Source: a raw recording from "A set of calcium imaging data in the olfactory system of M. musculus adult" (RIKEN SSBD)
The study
In vivo two-photon GCaMP imaging at several levels of the adult mouse olfactory system, comparing activity during nasal airflow (natural breathing, artificial sniffing or continuous flow) and during odors at several dilutions.

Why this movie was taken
It is one trial of a concentration series (octylamine, 'Pna' and blank trials), not picked for what it shows. A living, tracheotomized mouse; olfactory bulb mitral/tufted cells with GCaMP3 (brighter when calcium rises), inferred to be dendrites in glomeruli. Odor and dilution (octylamine 1:2700) are inferred from the file label, as is artificial sniffing at one cycle per 0.6 s. Both panels show the same 509 x 24 µm strip. Top: fluorescence, gray, lightly smoothed. Bottom: dF/F against the 48-53 s mean, 4 µm blur: black no change, red +30%, yellow +80%, white +150% or more, blue -25%, cyan -50%. 207 frames, 0.106 s apart, each the mean of 3 scans, cover 48.0-69.8 s of a 73 s recording. Odor timing is not recorded; onset near 55 s is inferred from sampled trials of the series. No motion or bleaching correction; detector offset not subtracted.

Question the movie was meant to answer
Does the calcium signal along the strip change during the octylamine trial or with the sniff cycle, and if so where, when and in which direction?

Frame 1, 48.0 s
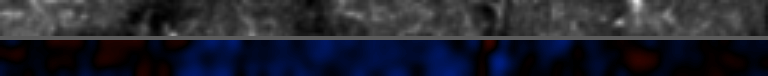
The strip crosses the olfactory bulb's input layer, where mitral and tufted cells probably spread their apical dendritic tufts inside glomeruli. Olfactory sensory axons carrying one receptor type converge on each glomerulus and release glutamate onto those tufts. The resulting depolarization lets calcium in, and GCaMP3 brightens, while periglomerular and short-axon cells restrain the output. In other work, airflow alone can drive this pathway, partly because many sensory neurons are mechanosensitive, so activity can follow sniffing without odor. Here the tracheotomy separates nasal airflow from breathing, and the trial asks what dilute octylamine adds to an inferred 0.6 s sniff rhythm.

The bulb is now in its pre-odor state, about 7 s before the inferred onset. Resting GCaMP3 fluorescence shows mottled neuropil with a few brighter processes, interrupted by dark gaps that are probably vessels or borders between glomeruli. Calcium is not uniform: a stretch of roughly 200 µm in the middle sits modestly below its own 48–53 s mean, while small patches toward both ends sit slightly above. Neighboring dendrites in that middle stretch may share a trough between sniff-driven inputs, but a slow spontaneous dip or tissue motion could look the same. Only recurrence at the sniff period would tell them apart.

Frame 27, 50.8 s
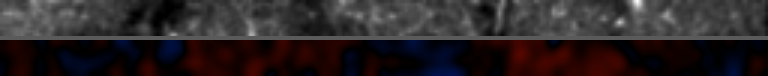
The bulb remains in its pre-odor state, but its dendritic calcium already swings about once every 0.6 s, so airflow from the presumed artificial sniffs probably drives it. The 200 µm middle stretch I treated as one unit splits in two. Its second part, about 105 µm of neuropil, crests near 48.8, 49.4, 50.0 and 50.6 s, up to 10% above baseline, and sinks nearly as far in between. Its first 100 µm, bounded by dark gaps, swings by only about 4% and crests roughly 0.15 s later, so the two often show opposite signs: the first is up at 48.4 and 50.8 s, the second at 49.4 s.

Units of this size fit glomeruli, whose tufts share one receptor's input, so each may follow airflow with its own latency. In other work, the latency of glutamate input differs between glomeruli and repeats from sniff to sniff during odor (PMC8059884). The fixed delay argues against a uniform brightness change, and landmarks hold position, though slight sniff-timed axial motion could add to the swings. They come and go without net trend.

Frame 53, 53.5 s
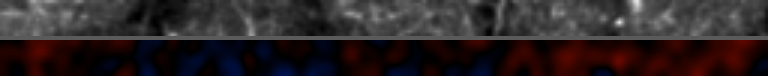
The pre-odor bulb keeps its airflow-paced rhythm, and each territory holds its own place in the cycle. The 105 µm neuropil crests at 51.2, 51.8, 52.4 and 53.0 s, reaching 6–11% above baseline, and sinks 4–8% below between crests. The first middle territory follows each crest by about 0.15 s, so it is low at 51.2 s, stays near baseline as the rest of the strip sinks at 52.1 s, and is high at 53.1 s. The longer stretch beyond the next dark gap swings nearly in step with the 105 µm neuropil, more weakly, dipping at 52.8 s and 53.3 s and rising again by 53.5 s.

Staggered timing with borders near the dark gaps fits glomeruli whose axons deliver airflow-driven input at different latencies, perhaps shaped by local inhibition. Fine processes hold their place, so sideways motion explains little, and one axial movement would not by itself give neighbors a steady delay. Recurrence every 0.6 s in all territories supports sniff coupling, although no airflow record confirms it. No lasting shift has begun.

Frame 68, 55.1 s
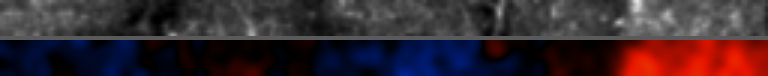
The bulb now gives its first odor-like response. The mitral/tufted dendrites in the last 95 µm or so go from slightly below baseline at 55.0 s to roughly 25–30% above it at 55.1 s, filling the territory up to an abrupt edge. The timing fits the inferred onset: octylamine probably activated the sensory axons of one glomerulus, whose glutamate release depolarized the tufts together. The rise starts where this territory's next sniff upswing was due, but it is already about three times larger than any earlier one. A strong spontaneous or airflow-driven burst remains possible until persistence is seen. Motion is unlikely, since processes hold position and adjoining neuropil stays near baseline. The long stretch I treated as one unit is therefore at least two; its halves already differed across this edge at 54.3 s.

Before this, the 105 µm neuropil keeps its 0.6 s cycle, cresting at 54.2 and 54.8 s and sinking at 53.9, 54.6 and again by 55.1 s. Its latest fall resembles earlier ones, so it does not show odor-evoked inhibition.

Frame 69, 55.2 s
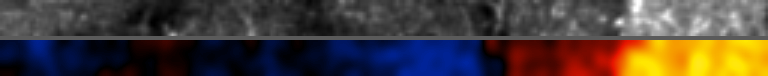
The odor-like response is still building and now involves a second territory. Within a single 0.1 s step, dendritic calcium in the end territory climbs from about 25% to about 70% above baseline. This far exceeds any pre-odor swing, so strong, synchronized sensory input looks likelier than a spontaneous burst. GCaMP3 reports calcium with a lag, so the underlying firing probably began earlier.

The adjoining 75 µm or so, near baseline at 55.1 s, rises about 15% and stops at the dark gap on its far side. Out-of-focus light may blur the shared border, but a rise filling this whole territory suggests a second glomerulus, either with weaker or later octylamine input or excited laterally by its neighbor. A sniff-timed upswing is also possible, because its amplitude is not far above earlier fluctuations.

Beyond the gap, the middle neuropil is about 11% low, so the activation is local. That dip could be the sniff trough or lateral inhibition; one frame cannot separate them.

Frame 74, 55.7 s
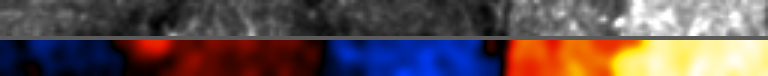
The odor-like response has now recruited a second, probably separate glomerulus. Dendritic calcium in the 75 µm territory jumps from about 15% to 40% above baseline at 55.3 s and crests near 60% at 55.4 s, too large for the sniff upswing I allowed. It sags to about 40% at 55.6 s and recovers, while the end territory passes 100%, barely dips and reaches about 125%. That persistence makes a spontaneous burst less likely. The differing courses argue against spillover of light and probably reflect weaker octylamine drive; the sag may be the sniff rhythm or early local inhibition.

The adjoining 105 µm of neuropil stays about 12–16% low throughout and misses the crest due near 55.4 s, so suppression of its airflow-driven activity now looks plausible; no pre-odor low lasted a whole sniff. The first middle territory rises to about 20% by 55.5–55.6 s and fades, on its usual late phase but about three times larger than any pre-odor swing, so it probably answers the onset briefly. At one edge of the dark gap before it, a small structure also brightens to about 25–30%.

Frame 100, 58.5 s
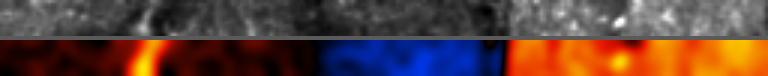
The octylamine-like response is now sustained, declining, and strongly paced by the presumed sniff. Dendritic calcium in the end glomerulus crests every 0.6 s, from about 130% above baseline at 55.8 s to 85% at 58.3 s, with troughs falling from about 80% to 50%. Its neighbor crests about 0.1 s later each time, from nearly 80% to 57%. Receptor adaptation and inhibition of axon terminals probably both contribute to the decline. The first middle territory's brief extra rise fades by about 57.3 s.

The 105 µm neuropil stays low, sinking gradually to about 19% below baseline by 58.2 s, and its sniff swings shrink to less than half. This favors suppression over a missed sniff or slow drift. Lateral inhibition is one explanation; reduced sensory drive is another, since in other work mitral/tufted suppression usually accompanied a fall in glutamate input (PMC8059884).

At the dark gap before the first middle territory, the structure bright since 55.3 s proves to be the upper end of a process. Its lower part brightens from about 57.2 s and reaches about 75%, so one cell is probably accumulating calcium with a delay; the fixed landmarks make axial motion less likely.

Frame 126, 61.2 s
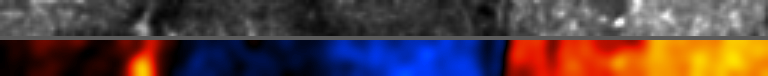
The octylamine-like response continues to decline slowly while the olfactory axons are still driven once per presumed sniff. Dendritic calcium in the end glomerulus crests every 0.6 s, from about 77% above baseline at 58.8 s to 65% at 61.2 s, and each trough is lower, from about 40% to 23%. Its neighbor follows roughly 0.1 s behind, cresting near 50%; at 61.2 s both are rising from a trough, the neighbor only to about 33% so far. The constant delay suggests later input or slower local inhibition in the neighbor.

The 105 µm neuropil stays 16–21% low with only a faint sniff ripple. A loss of both level and rhythm fits tonic inhibition or reduced airflow-driven input better than drift. The far-end neuropil instead crests at about 10%, slightly above its earlier swings.

The bright process widens at its lower end into a body about 8 µm across, so it is probably a juxtaglomerular cell between glomeruli. Its calcium nears 100% around 60.4 s without following the glomerular troughs deeply, then falls to about 65% by 61.2 s as its upper part dims too.

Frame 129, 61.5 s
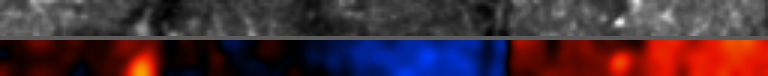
The two octylamine-responding glomeruli are emptying of calcium together, probably because olfactory axon drive has paused between presumed sniffs. Dendritic calcium in the end glomerulus slips slightly by 61.3 s, then falls steeply from about 57% to 30% above baseline by 61.5 s. Its neighbor crests near only 33% at 61.3 s, well below its earlier 50%, and then drops to about 12%. A fall this fast probably combines calcium clearance with GCaMP3's own decay. The next trough expected after 61.0 s is near 61.6 s, which fits sniff timing, but odor ending would begin the same way and would explain the neighbor's weak crest; only a rebound would separate them.

One compact structure in the neighbor is still near 40% as the surrounding neuropil empties, perhaps a juxtaglomerular cell body or thick dendrite that clears calcium slowly.

The first middle territory instead recovers from about −5% to baseline, on its usual later phase, so a uniform dimming is unlikely. The 105 µm neuropil stays about 15% low, so its suppression has not clearly lifted. The bright process keeps fading, from about 65% to 50% in its lower body.

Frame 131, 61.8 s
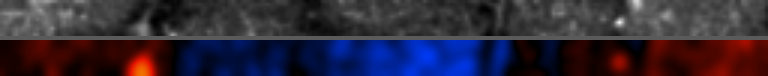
The two octylamine-responding glomeruli have now lost most of their dendritic calcium, as if their axon drive has nearly stopped. The end glomerulus drops from about 30% to 18% and then 10% above baseline, its lowest since the response began and well below the last troughs of 23–35%. Its neighbor falls from about 12% to near baseline. The smaller second step fits decay with little fresh input, at a speed probably close to GCaMP3's own limit. This depth makes odor ending likelier than I judged, although a deeper sniff trough or stronger inhibition could still rebound.

The compact structure empties too, from about 40% to 15–20%, so I was probably wrong that it clears slowly; it mainly started higher. The first middle territory sinks again to about −6%, resembling its earlier swings. The bright process fades further, to about 43% in its lower body, while the far-end neuropil rises, arguing against uniform dimming. The 105 µm neuropil remains 15–20% low, so its suppression outlasts its neighbors' activity so far.

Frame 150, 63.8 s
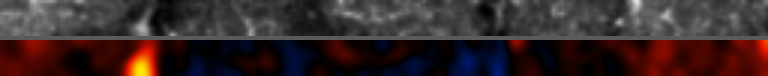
The octylamine-like response has ended, and the bulb returns to airflow-paced swings. The end glomerulus dips to about −10% at 62.3 s and then crests near 5–10% at 62.5, 63.1 and 63.7 s instead of the earlier 65% or more. That missing rebound favors odor ending over a deep sniff trough. Its neighbor stays modestly raised from about 62.5 s, near 5–10%, with only weak swings, so some activity there may outlast the odor.

The 105 µm neuropil regains its rhythm as soon as its neighbors empty. It jumps to about −7% at 62.0 s, swings between roughly −16% and −7% over the next two sniffs, and reaches baseline at 63.8 s. Its suppression therefore eases promptly when the response ends, which argues against steady drift, while its lowered mean recovers more slowly. The far-end neuropil crests at about 17% at 62.0 s, its largest rise so far, perhaps released as the response ends.

The bright process with its cell body dips to about 30% at 62.0–62.2 s and climbs back to 75% by 63.8 s. A second rise after the glomeruli quiet suggests an offset response or release from inhibition.

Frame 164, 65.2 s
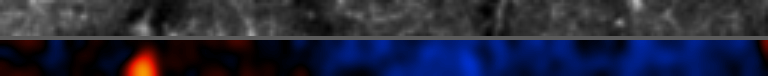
The bulb has settled into airflow-paced fluctuations, but one of the glomeruli that answered the odor now drops below its resting calcium. The end glomerulus crests at 63.7, 64.3 and 64.9 s, from about 10% down to 3%, with lows of −5 to −9% between them. This 0.6 s spacing supports sniff coupling, which the far-end neuropil shares. The neighbor stays slightly raised until 64.4 s, then steps down to about −5% by 64.6 s and −8% by 65.2 s, missing the 64.9 s upswing.

Its fall probably reflects adapted sensory axons, lingering local inhibition or both. Its fine structure still matches the pre-odor pattern, so axial drift is not obvious, and the far-end neuropil keeps returning to baseline or above, which argues against general bleaching.

The 105 µm neuropil keeps swinging, from about −12% to near baseline at 64.9 s, so its mean is still lowered. The bright cell body beside the first middle territory holds near 70–75% until 64.9 s and then falls to about 50%, ending its second rise.

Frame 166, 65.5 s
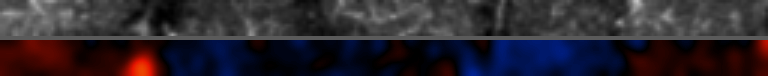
The bulb goes through another airflow-paced upswing, and it shows that the post-odor depression holds in only one of the two responding glomeruli. Dendritic calcium in the end glomerulus climbs from about −9% at 65.2 s, through −4% at 65.4 s, to roughly 4% above baseline at 65.5 s, so its low was mostly a sniff trough. Its neighbor stays at −7 to −8% throughout, missing the upswing as it did at 64.9 s. Adapted axons or lingering inhibition could explain this.

The 105 µm neuropil returns near baseline about 0.6 s after its last rise, so it follows the sniff too, from a lowered mean. The first middle territory instead slips to about −3% as the far-end neuropil rises, in keeping with its later phase; these differences argue against uniform brightening. The bright cell body keeps declining, from about 50% to 37%.

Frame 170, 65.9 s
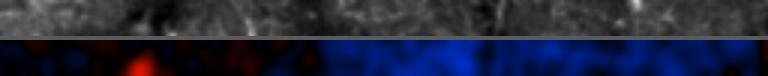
The bulb completes one airflow-paced cycle, with each territory peaking at its own moment before most of the strip sinks together. Dendritic calcium in the end glomerulus has already peaked at 65.5 s. The 105 µm neuropil and far-end neuropil crest at about 65.55–65.6 s, and the first middle territory climbs from −3% to about +5% at 65.7 s, roughly 0.15 s behind. These lags probably reflect differences in axon input latency and local inhibition.

By 65.9 s the end glomerulus is near −8%, about 0.6 s after its previous trough. The neighboring odor responder lifts only slightly at 65.6 s, then sinks to about −10%.

The 105 µm neuropil falls from baseline to about −12% in 0.3 s. This is an ordinary sniff trough from a still slightly lowered mean. It differs from the response period, when the same neuropil sat continuously near −17 to −21% with its rhythm nearly lost, so odor-period suppression remains the better reading of that earlier low. The bright cell body fades to about 25%, following its separate, slower decline.

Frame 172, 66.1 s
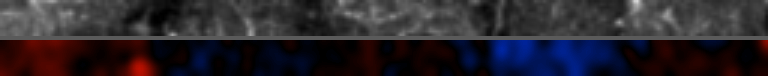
Another airflow-paced upswing begins, and the 105 µm neuropil again rejoins it. Its dendritic calcium recovers from about −12% to −9% at 66.0 s, then reaches baseline across most of its width at 66.1 s, much as it did at 65.5 s. The end glomerulus leads, already near baseline at 66.0 s, and the far-end neuropil climbs to about 6%. These rises come about 0.6 s after the previous ones, strengthening sniff coupling. Repeated returns to baseline argue against steady drift or bleaching as the cause of this neuropil's lowered mean; suppression that is waning fits better.

The neighboring odor responder stays near −10%, missing a third upswing while the territories on both sides rise. A uniform brightness change cannot explain that; its axons are probably adapted, or its tufts still inhibited. The first middle territory sits slightly low as the others rise, consistent with its later phase. The bright cell body fades to about 20%.

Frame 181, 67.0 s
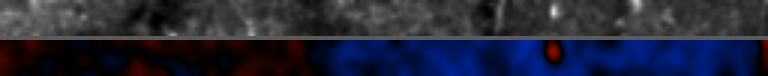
The bulb runs through two airflow-paced cycles, and a single compact structure inside the neighboring odor responder now activates on its own. The end glomerulus reaches troughs near −9% at 66.4 and 67.0 s, and the 105 µm neuropil crests about 3–4% above baseline at 66.2 and 66.8 s. Both follow a 0.6 s rhythm, strong support for sniff coupling, with the end glomerulus again falling first. The 105 µm neuropil now swings on both sides of baseline, so its mean has nearly recovered.

The neighbor's neuropil stays 6–9% low through both upswings, yet a faint spot within it, about 4–5 µm wide, brightens from 66.6 s and stays bright at 67.0 s as the surrounding strip sinks. It is probably a small juxtaglomerular cell or thick dendrite firing in its own burst. Axial motion is less likely because nearby landmarks hold steady, but a passing fluorescent cell remains possible. The far-end upswing, about 12%, is larger than the last, while the bright cell body beside the first middle territory fades close to baseline.

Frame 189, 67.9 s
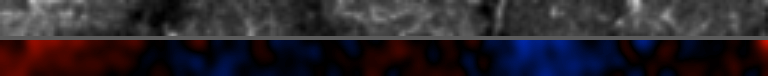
The bulb completes another airflow-paced cycle and starts the next, while the compact structure's separate burst dies away. Calcium in the 105 µm neuropil climbs from about −10% at 67.1 s to just above baseline at 67.4 s, sinks to −11% by 67.7 s and returns at 67.9 s; far-end neuropil peaks with it, near 12% and then 8%. The end glomerulus again starts recovering first, and the first middle territory peaks later, at 67.5 s. This repeated order suggests stable differences in input latency and inhibition.

The compact structure fades steadily from about 20% above its surroundings to about half that by 67.6 s and has lost its rise by 67.9 s, without following the sniff troughs. It dims in place and remains faintly visible, so a resident juxtaglomerular cell or dendrite clearing calcium now looks likelier than a passing cell. The surrounding odor responder stays 4–9% low with little rhythm, probably still adapted or inhibited. The bright cell body beside the first middle territory no longer stands out, so its slow activation has essentially ended.

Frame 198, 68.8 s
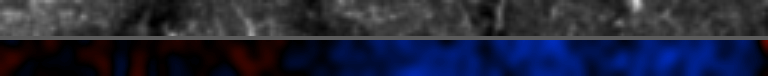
The bulb repeats its airflow-paced cycle, and the neighboring octylamine responder stays the least active part of it. Calcium in the 105 µm neuropil falls from slightly above baseline at 67.9 s to about −10% by 68.3 s, crests near +5% at 68.5 s, then sinks to about −8%. The end glomerulus follows but only just regains baseline, while the first middle territory peaks later, at 68.1 and 68.7 s. Both rhythms remain near 0.6 s.

At 68.7 s the end glomerulus has already dropped, and the 105 µm neuropil is falling everywhere. The 30 µm beside the first middle territory still looks raised mainly because it runs about 5% higher than the far side, not because it peaks as late as that territory.

The neighboring responder stays 7–11% low, about 7 s after its response ended, with swings of only about 1%. Because it followed the pre-odor sniffs by nearly 4%, intrinsically weak airflow sensitivity looks less likely than adaptation or prolonged inhibition, although local axial drift could contribute.

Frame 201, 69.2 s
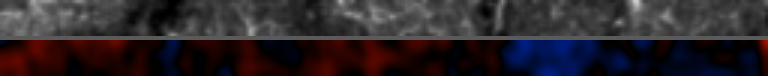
The bulb produces another airflow-paced upswing in the same order as before, so the relative timing of its glomeruli remains stable. Calcium in the end glomerulus recovers first, from about −11% at 68.8 s to near −4% at 69.0 s and +3% at 69.1 s, then slips back to around baseline by 69.2 s. The 105 µm neuropil is still low at 69.0 s, rises at 69.1 s and is about 4% up at 69.2 s. The first middle territory dips while these rise and climbs last, consistent with later input.

The two sides of the 105 µm neuropil rise together at 69.1 s while the first middle territory is low. The side nearest that territory again runs about 4% higher, so it differs in level rather than in timing.

Most of the neighboring odor responder stays near −7 to −10%, missing another upswing. Its edge beside the end glomerulus comes closer to baseline, perhaps from blurred or interdigitating tufts. Its lowered calcium still favors adaptation or inhibition, with local axial drift not excluded.

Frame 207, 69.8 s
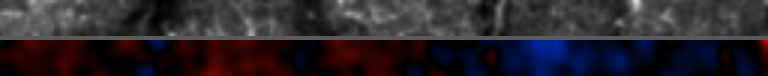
The bulb finishes the recording on another airflow-paced cycle, still without restoring the neighboring odor responder. Calcium in the end glomerulus falls by 69.3 s and recovers first, near baseline at 69.6–69.7 s, then slips again by 69.8 s. The 105 µm neuropil bottoms near −10% at 69.5 s and returns at 69.7–69.8 s, about 0.6 s after its last upswing. The first middle territory peaks at 69.3 s, as the 105 µm neuropil starts falling, and is rising again at 69.8 s, when its next crest is about due, so their lag looks unchanged.

Within the 105 µm neuropil, the side next to the first middle territory bottoms near −7% and ends at about +6%, while the far side bottoms near −13% and only regains baseline. The far side was also the more deeply suppressed during the response, so it is probably recovering more slowly or belongs to a separate glomerulus.

The neighboring responder stays 6–9% low, about 8 s after its response ended. Adaptation or prolonged inhibition remains plausible, but the recording ends before recovery could separate either from local axial drift.

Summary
In the olfactory bulb, sensory axons carrying one receptor type drive mitral/tufted tufts within each glomerulus, and local interneurons restrain them; GCaMP3 reports the resulting dendritic calcium. Before the odor, territories that are probably glomeruli already swung by about 3–8% every 0.6 s, the end territory leading and the first middle territory lagging, consistent with airflow-driven input. At 55.1 s the end territory activated, cresting near 130% above baseline at 55.8 s. Its 75 µm neighbor followed from 55.2 s, reaching nearly 80%, and the first middle territory rose briefly to about 20%. Both main responders waxed and waned with every presumed sniff while declining, then emptied from 61.3 s to about 62 s, probably because octylamine drive ended. Meanwhile the 105 µm neuropil fell to 12–21% below baseline and nearly lost its rhythm. The rhythm returned from 62.0 s and its mean recovered gradually. The neighbor dropped below baseline near 64.5 s and stayed about 5–11% low with little rhythm to the end.

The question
Yes. Two territories at one end, together about 170 µm, rise from 55.1–55.2 s and are back near baseline by 62.0 s. The 105 µm neuropil goes the other way over the same window. A rhythm near 0.6 s runs throughout the recording in most territories, before, during and after the response; it is largest in the responders during the odor. In the blank trial of the series the end territory shows no sustained rise, which supports octylamine as the cause there. The blank does show a weaker lowering of the 105 µm neuropil (about 9%, rhythm kept) and a small rise of the neighbor (about 9%), so part of those changes may come from the delivery itself or residual odor. The lowering is deeper in all three octylamine trials, though the dilution series also differs in its time course. Odor and sniff timing were not recorded, so both remain inferences, and inhibition cannot be told from reduced sensory drive; in other work suppression often accompanied less glutamate input (PMC8059884). Axial motion could contribute to small swings, but hardly to the main response.

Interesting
1. The neighboring responder drops below baseline about 2.5 s after the odor response and loses most of its sniff rhythm, while the end glomerulus resumes it. In the blank the neighbor keeps its rhythm. Adapted axons or prolonged inhibition could explain this. The difference is clear; its cause is uncertain. Its fine structure stays largely unchanged, but local axial drift is not excluded. Longer recordings with a calcium-insensitive reference and axonal calcium imaging would help.

2. A process with a body about 8 µm wide, beside the first middle territory, is probably a juxtaglomerular cell. Its upper end brightens from 55.3 s and its body from about 57.2 s, nearing 100% at 60.4 s. It dips at 62.0 s, climbs back to about 75% near 64 s and fades by 67–68 s. The same delayed rise occurs in the stronger octylamine trials and not in the blank, so it is probably odor-linked. I am fairly sure of the change, but not of cell identity. Volumetric imaging with sparse labeling would test it.

3. Territories crest in a stable order within each sniff: the end glomerulus first, the 105 µm neuropil about 0.07 s later and the first middle territory about 0.15 s after that. During the odor the end glomerulus crests about 0.06 s earlier than before, and it shifts earlier in the stronger octylamine trials too. This could reflect input latency, stronger drive or inhibition. Confidence is good for the order and moderate for the shift. Faster imaging with recorded airflow, varied sniff rate and locally blocked GABA receptors would separate these.

